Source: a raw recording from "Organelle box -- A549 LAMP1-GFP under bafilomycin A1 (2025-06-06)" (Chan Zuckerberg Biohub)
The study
Live, uninfected A549 human lung adenocarcinoma cells, GFP-tagged at the endogenous LAMP1 gene, were given bafilomycin A1 (5 or 50 nM), which blocks lysosomal acidification, or the vehicle DMSO. Imaging began about 3 h or 20 h after treatment; each of the six conditions has nine fields.

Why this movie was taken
It is one field of well 05 (5 nM bafilomycin A1, added 3 h before the first frame), one of many recorded to compare dose and treatment time; nobody chose it for what it shows. Top left: LAMP1-GFP (lysosome marker). Top right: brightfield, one plane. Bottom left: nuclear stain. Bottom right: merge, GFP green and nuclei magenta. Spinning-disk confocal, 0.349 µm per pixel. Only 4 frames, at 3, 4.65, 5.65 and 6.65 h after treatment, so cells can move, divide or detach unseen. There is no frame before treatment. GFP is a maximum projection that may not span the cells' whole depth. Fluorescence is reduced in size and shown at fixed contrast with gamma 0.7; the brightest parts can saturate. Bleaching, drift and focus are uncorrected. Fields of one well may overlap.

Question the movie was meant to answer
Do the brightness, size, number or position of LAMP1-GFP structures, or the cells and nuclei, change between about 3 and 6.65 h in 5 nM bafilomycin A1, and how does this compare with vehicle and the other conditions?

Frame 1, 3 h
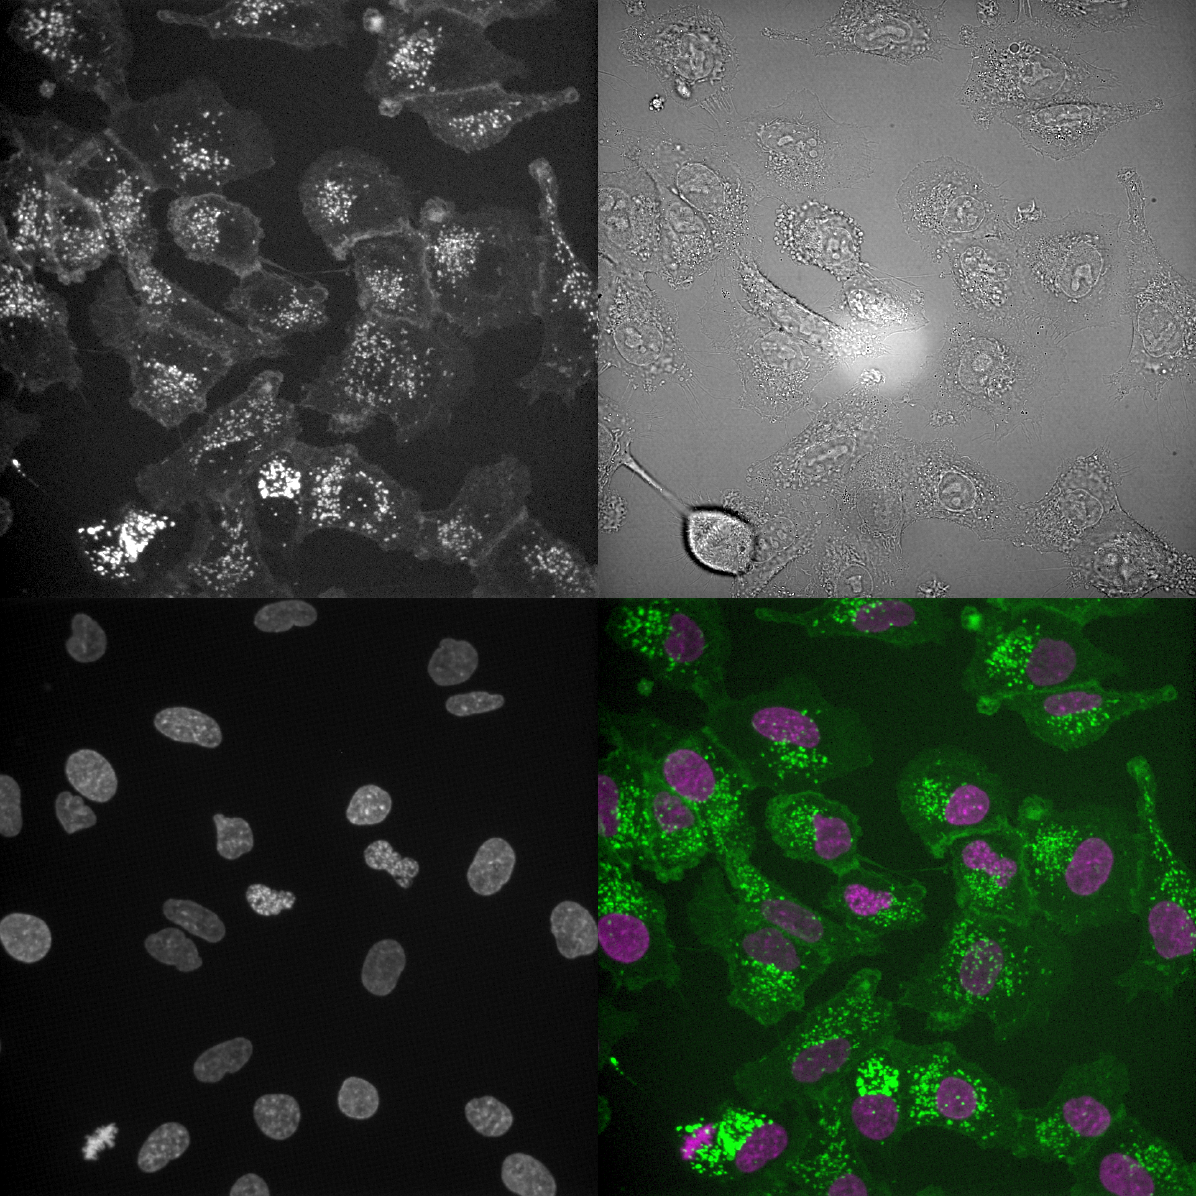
LAMP1 is a heavily glycosylated protein of late endosome and lysosome membranes, so the GFP-tagged endogenous protein maps these organelles in each A549 cell. Normally the V-ATPase pumps protons into lysosomes, activating their hydrolases, while microtubule motors move them between the cell centre and the periphery. Bafilomycin A1 blocks that pump. In other cells this stalls degradation and autophagic clearance, and lysosomes may swell or relocate. LAMP1-GFP reports membrane and position, not pH, so loss of acidity itself is not visible here.

After 3 h in 5 nM drug, most cells remain flat and attached, with many separate LAMP1 puncta gathered beside the nucleus and fewer toward the edge. Faint LAMP1 along cell margins and contacts probably reflects the pool at the plasma membrane. One cell is in mitosis: it has rounded up, still tethered by a thin process, and its chromosomes are condensed into an irregular plate. Its very bright LAMP1 is probably partly its lysosomes stacked in a thicker cell, but an interphase neighbour also holds an intense cluster, so cells differ. Two nuclei are lobed and coarsely speckled, possibly after faulty division. Without a pre-treatment frame, none of this can be assigned to bafilomycin.

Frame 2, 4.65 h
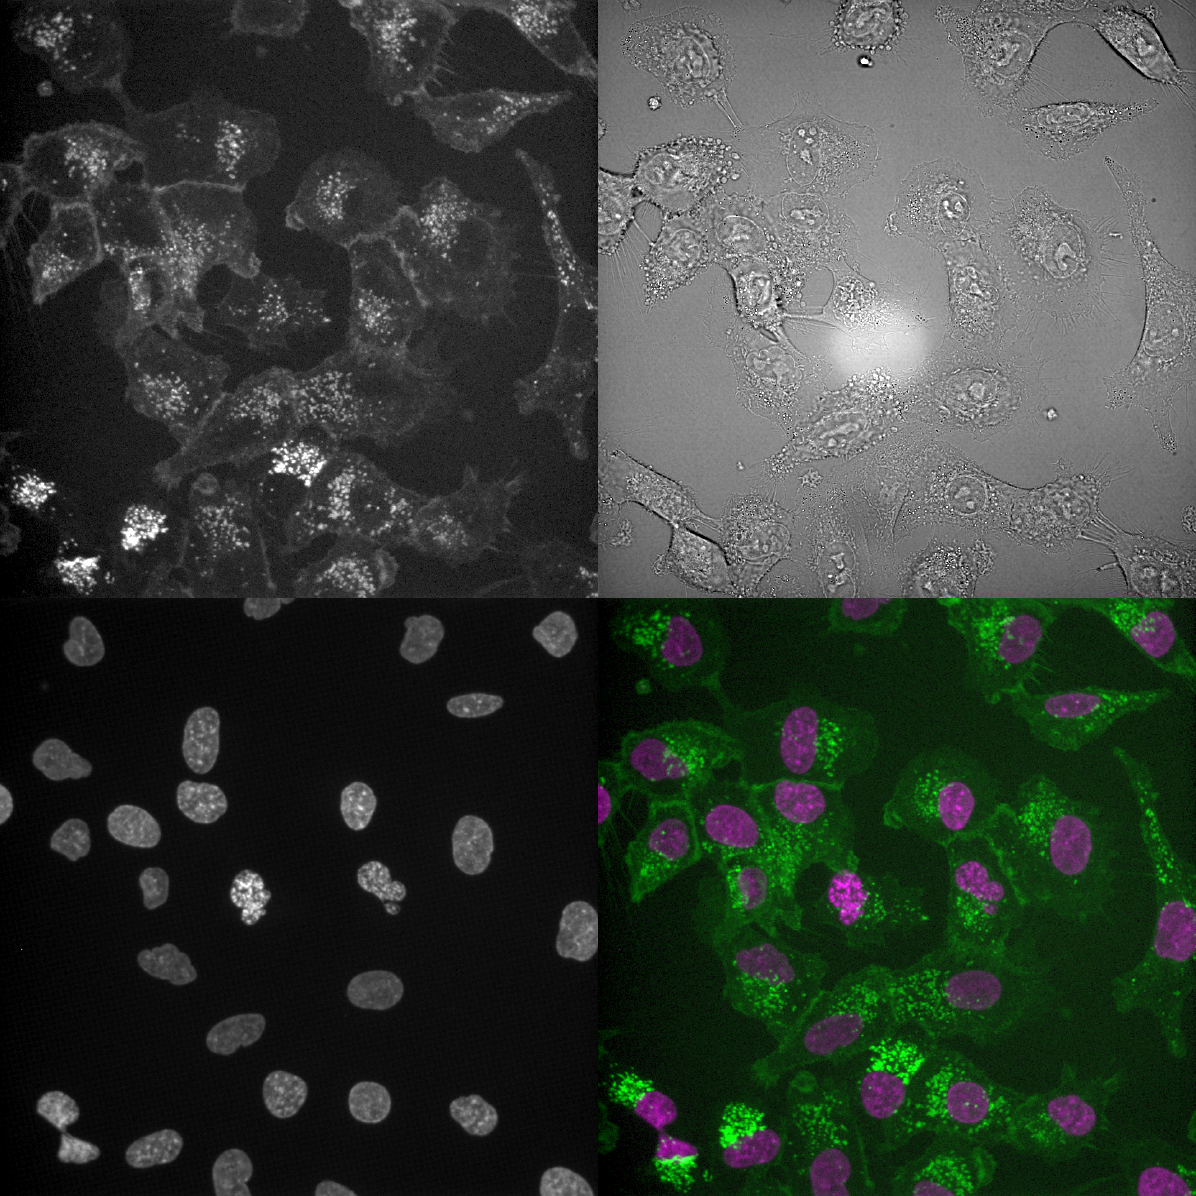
The mitotic cell has divided since 3 h: its chromosome plate has given way to two decondensed daughter nuclei in cells that have flattened but remain joined at a narrow neck. The nuclei taper toward each other at this neck. That may be a chromatin bridge, though they might simply be pressed close together there. Each daughter inherited a dense LAMP1 cluster, lying on the side away from the neck, so lysosomes were partitioned to both.

The clusters stay bright after flattening, so thickness alone does not explain the earlier brightness; these cells probably hold more LAMP1. The adjacent interphase cell now shows its own bright cluster, so part of the mass credited to the mitotic cell was probably this neighbour's.

In the central group, an elongated cell has pulled in to a short, thick body on thin tethers, and its nucleus, if it is the same cell, has shrunk from about 200 to 115 µm², with LAMP1 packed beside it. It is contracting, from stress or before rounding. Elsewhere cells migrate and rearrange contacts, with puncta still mostly juxtanuclear and not obviously swollen. Many puncta look dimmer, but bleaching or focus could cause this. One lobed nucleus brightens without shrinking, so extra dye uptake is likelier than chromatin condensation.

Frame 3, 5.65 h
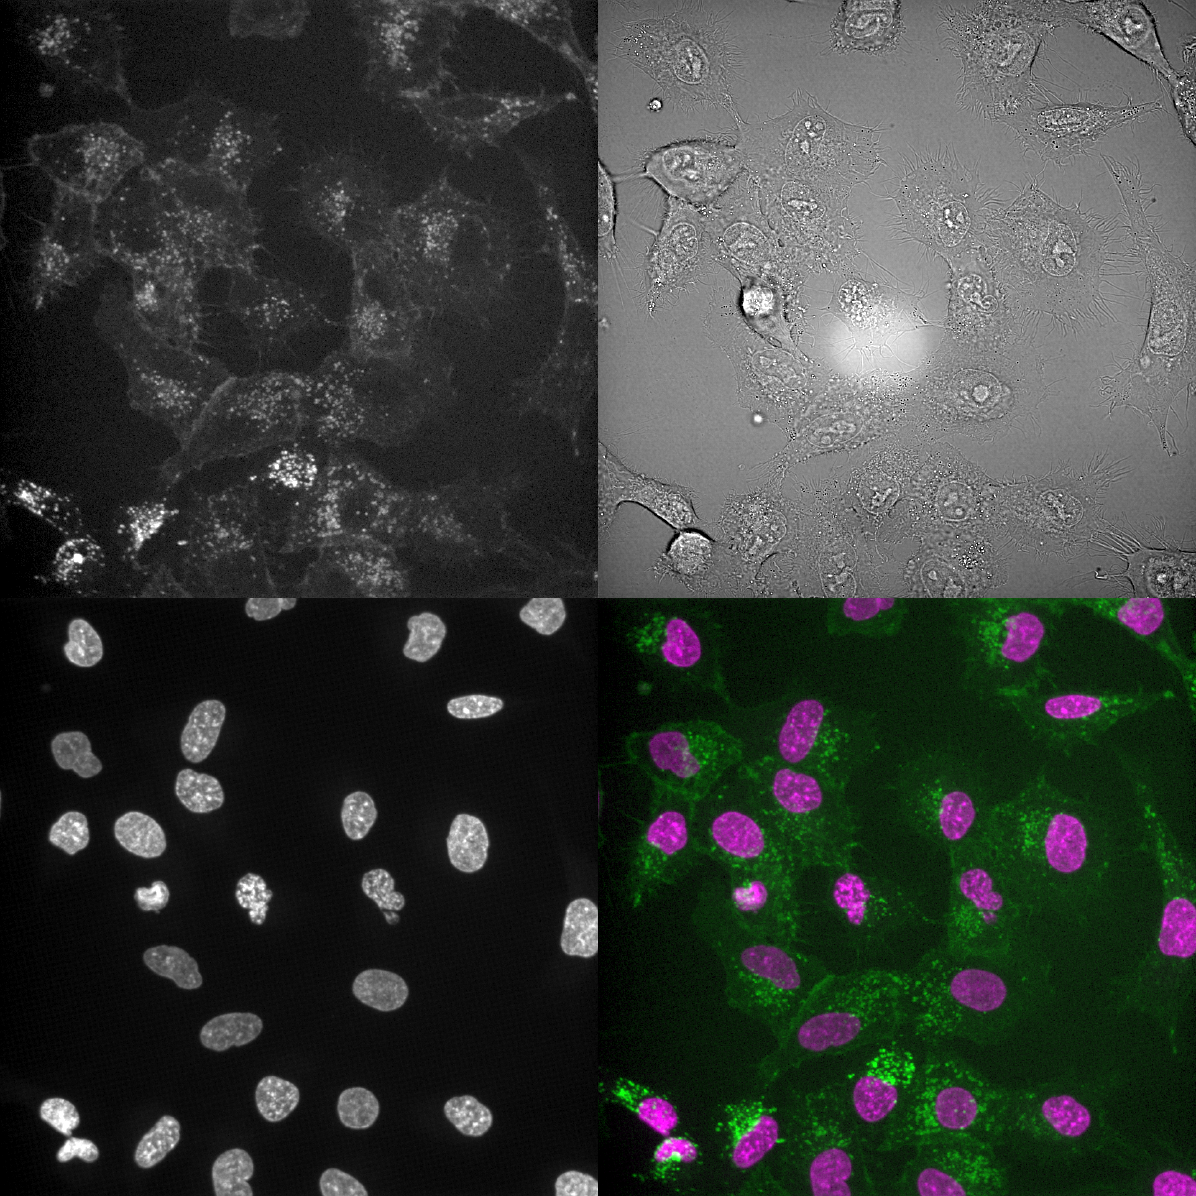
One daughter of the earlier division has changed course: it has rounded up, its nucleus is bent around a deep notch, and in that notch sits one very bright LAMP1 mass, probably lysosomes gathered near the centrosome, with other LAMP1 organelles scattered around it. Its sister stays spread, with puncta extending along its body. Since the division is so recent, rounding probably reflects stress or weak adhesion rather than a new mitosis. Both nuclei still narrow to the same thin neck, as bright relative to the nuclei as an hour ago, so a chromatin bridge remains possible. In other mammalian cells such a bridge delays final separation (PMC8699595).

In the central group, the contracted cell has rounded further and its nucleus has shrunk again, to about 70 µm², with bright, uneven chromatin. That could be early mitosis or dying-cell condensation; the shrinkage before condensation makes me lean toward death. The two coarsely clumped nuclei keep their lobed shapes, so neither is entering mitosis.

Many spread cells now carry a fringe of fine radial fibres, probably retraction fibres left as lamellae withdraw, though focus may help reveal them. Puncta remain juxtanuclear without clear swelling. LAMP1 dims while nuclear stain nearly doubles in typical cells, probably from bleaching, focus or dye uptake rather than lysosome loss.

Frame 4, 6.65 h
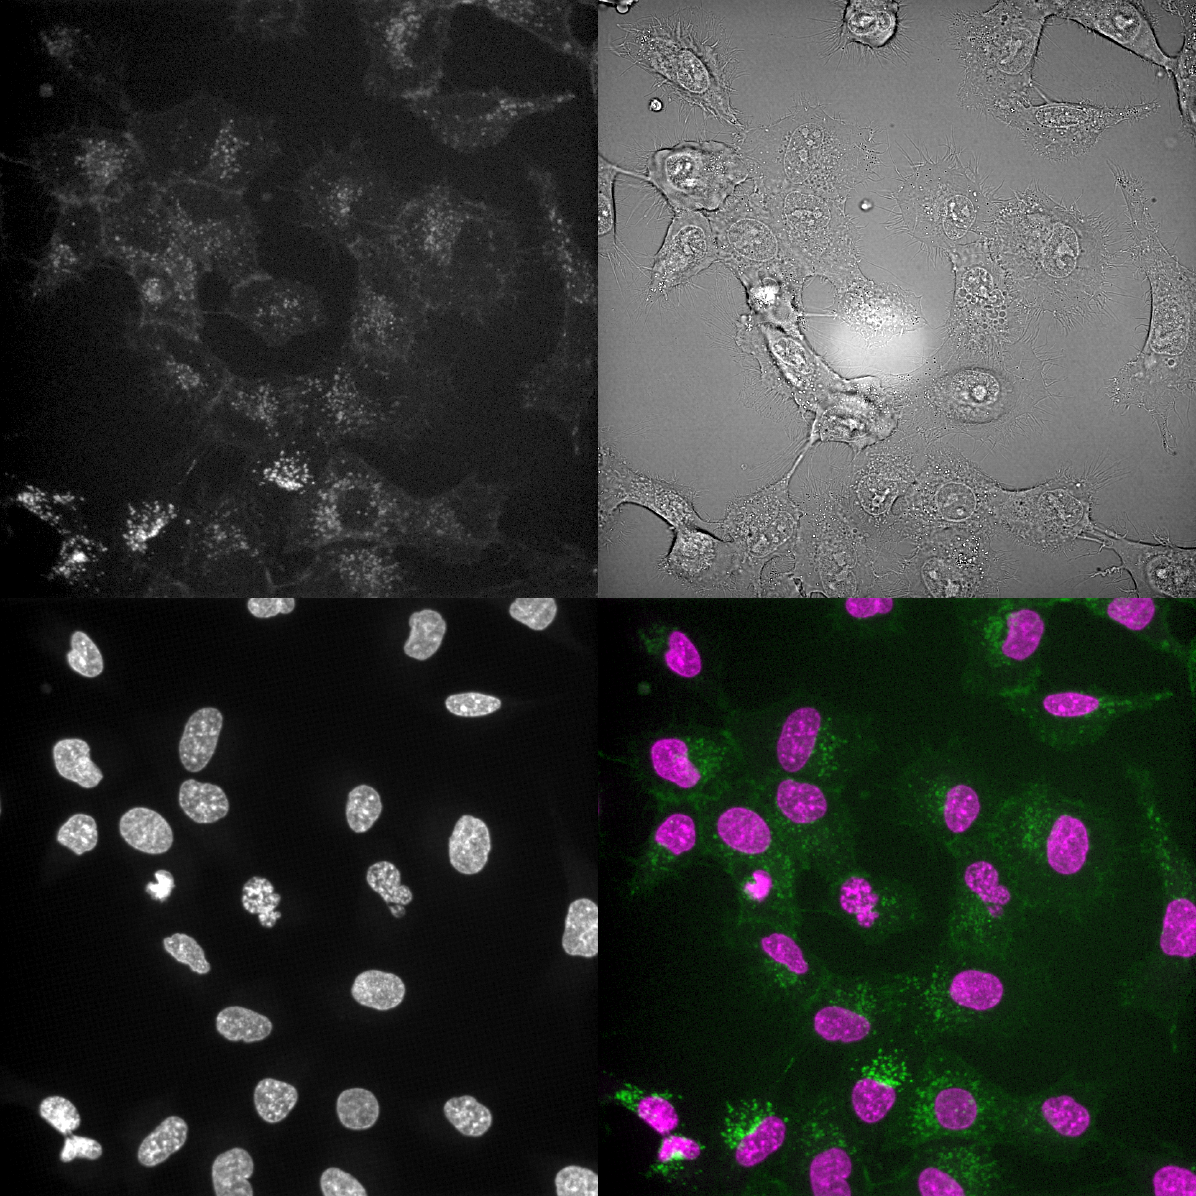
Cell shape changed more than lysosome layout in this hour. Next to the compact-nucleus cell in the central group, two previously flat neighbours have contracted into thick bodies, one trailing a long, thin process; their nuclei have shrunk, one from about 200 to 130 µm², and brightened. They probably lost adhesion or increased actomyosin tension, perhaps in response to the failing neighbour or as ordinary migration.

That neighbour's chromatin has condensed further into a small, notched mass of about 60 µm² with no sign of separating. This strengthens the case for death by pyknosis, though a stalled prometaphase remains possible. In contrast, the rounded daughter has partly re-spread, so its rounding was at least partly reversible, but its LAMP1 mass stays compact and the neck between the sister nuclei persists. The lobed nuclei persist in attached cells; one of these cells now holds a crowd of clear vacuoles, each 2 to 3 µm across, beside its nucleus. LAMP1 forms no rings there, so they are not evidently swollen lysosomes.

LAMP1 puncta dim further yet remain mostly juxtanuclear, without measurable widening. A vehicle field imaged alongside dims almost as much, so bleaching or another shared imaging effect is likelier than bafilomycin.

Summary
Lysosomes normally use the V-ATPase to acidify their lumen, while microtubule motors set their position. Bafilomycin A1 blocks the pump, but LAMP1-GFP reports only lysosomal membrane, so the loss of acidity itself is not visible here. From 3 to 6.65 h, LAMP1 puncta stayed mostly beside the nucleus, without obvious swelling, while their signal dimmed and the nuclear stain brightened in most cells. A cell at metaphase at 3 h had divided by 4.65 h, and each daughter had inherited a dense LAMP1 cluster. So at least one cell went from metaphase to two daughters in the drug, though their nuclei stayed joined at a thin neck, possibly a chromatin bridge. One daughter rounded at 5.65 h and partly re-spread by 6.65 h. In the central group, one cell had contracted by 4.65 h; its chromatin condensed at 5.65 h, then compacted further by 6.65 h, probably a death. By then two neighbours had contracted. Most other cells stayed attached, migrating and rearranging their contacts.

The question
This movie answers it partly. The brightest LAMP1 signal falls at each step, to about 43% of its 3 h level by 6.65 h. One vehicle field from the 3 h group falls to 48%, and one from the 20 h group to 42%, so the dimming is not specific to bafilomycin; bleaching is the likeliest shared cause. The juxtanuclear layout holds: about 59% of the brightest puncta lie within 5 µm of a nucleus in every frame, against 51 to 56% in the 3 h vehicle field. Puncta stay about 1 µm wide in both, close to the resolution limit, so small swelling could be missed. In one field given 50 nM for 20 h they look slightly wider, 1.1 to 1.3 µm. Crowded puncta and fading signal leave number unresolved. Nuclear stain roughly doubles here and in the 3 h vehicle field, perhaps through continued dye uptake. Cells and nuclei changed locally: one division (3 to 4.65 h), one probable death (contracting by 4.65 h, condensing from 5.65 h) and contraction of two neighbours (6.65 h). The 3 h vehicle field also has abnormal divisions and a blebbing cell, so these cannot be blamed on the drug. One 50 nM field (3 h group) has many more rounded cells at 6.65 h. With one field per condition, this comparison shows no clear 5 nM effect and cannot exclude a small one.

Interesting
1. A few cells near each other, including the dividing cell and its daughters, hold far more LAMP1 than the rest, and stay among the brightest throughout. They could be a clone with more tagged alleles or more lysosomes. The difference is fairly certain, its cause is not. Lineage tracking, an untagged LAMP1 antibody and autofluorescence controls would test this.

2. Two lobed, coarsely clumped nuclei persist for 3.65 h in attached cells, one of which gains a crowd of 2 to 3 µm vacuoles between 5.65 and 6.65 h, without LAMP1 rings. Earlier mitotic failure is a moderate guess; a link to the vacuoles is weak. Lamin staining, tracking from before treatment and a dextran or LAMP1 ring assay would help.

3. More cells show fine radial fibres at their edges in brightfield at 5.65 and 6.65 h, as two neighbours contract. They could be retraction fibres from weakening adhesion, but focus may reveal them. Vehicle fields gain the same fringe, so repeated illumination or culture conditions are likelier causes than bafilomycin. Unilluminated fields imaged once at the end, focal stacks, and paxillin and actin imaging would decide.

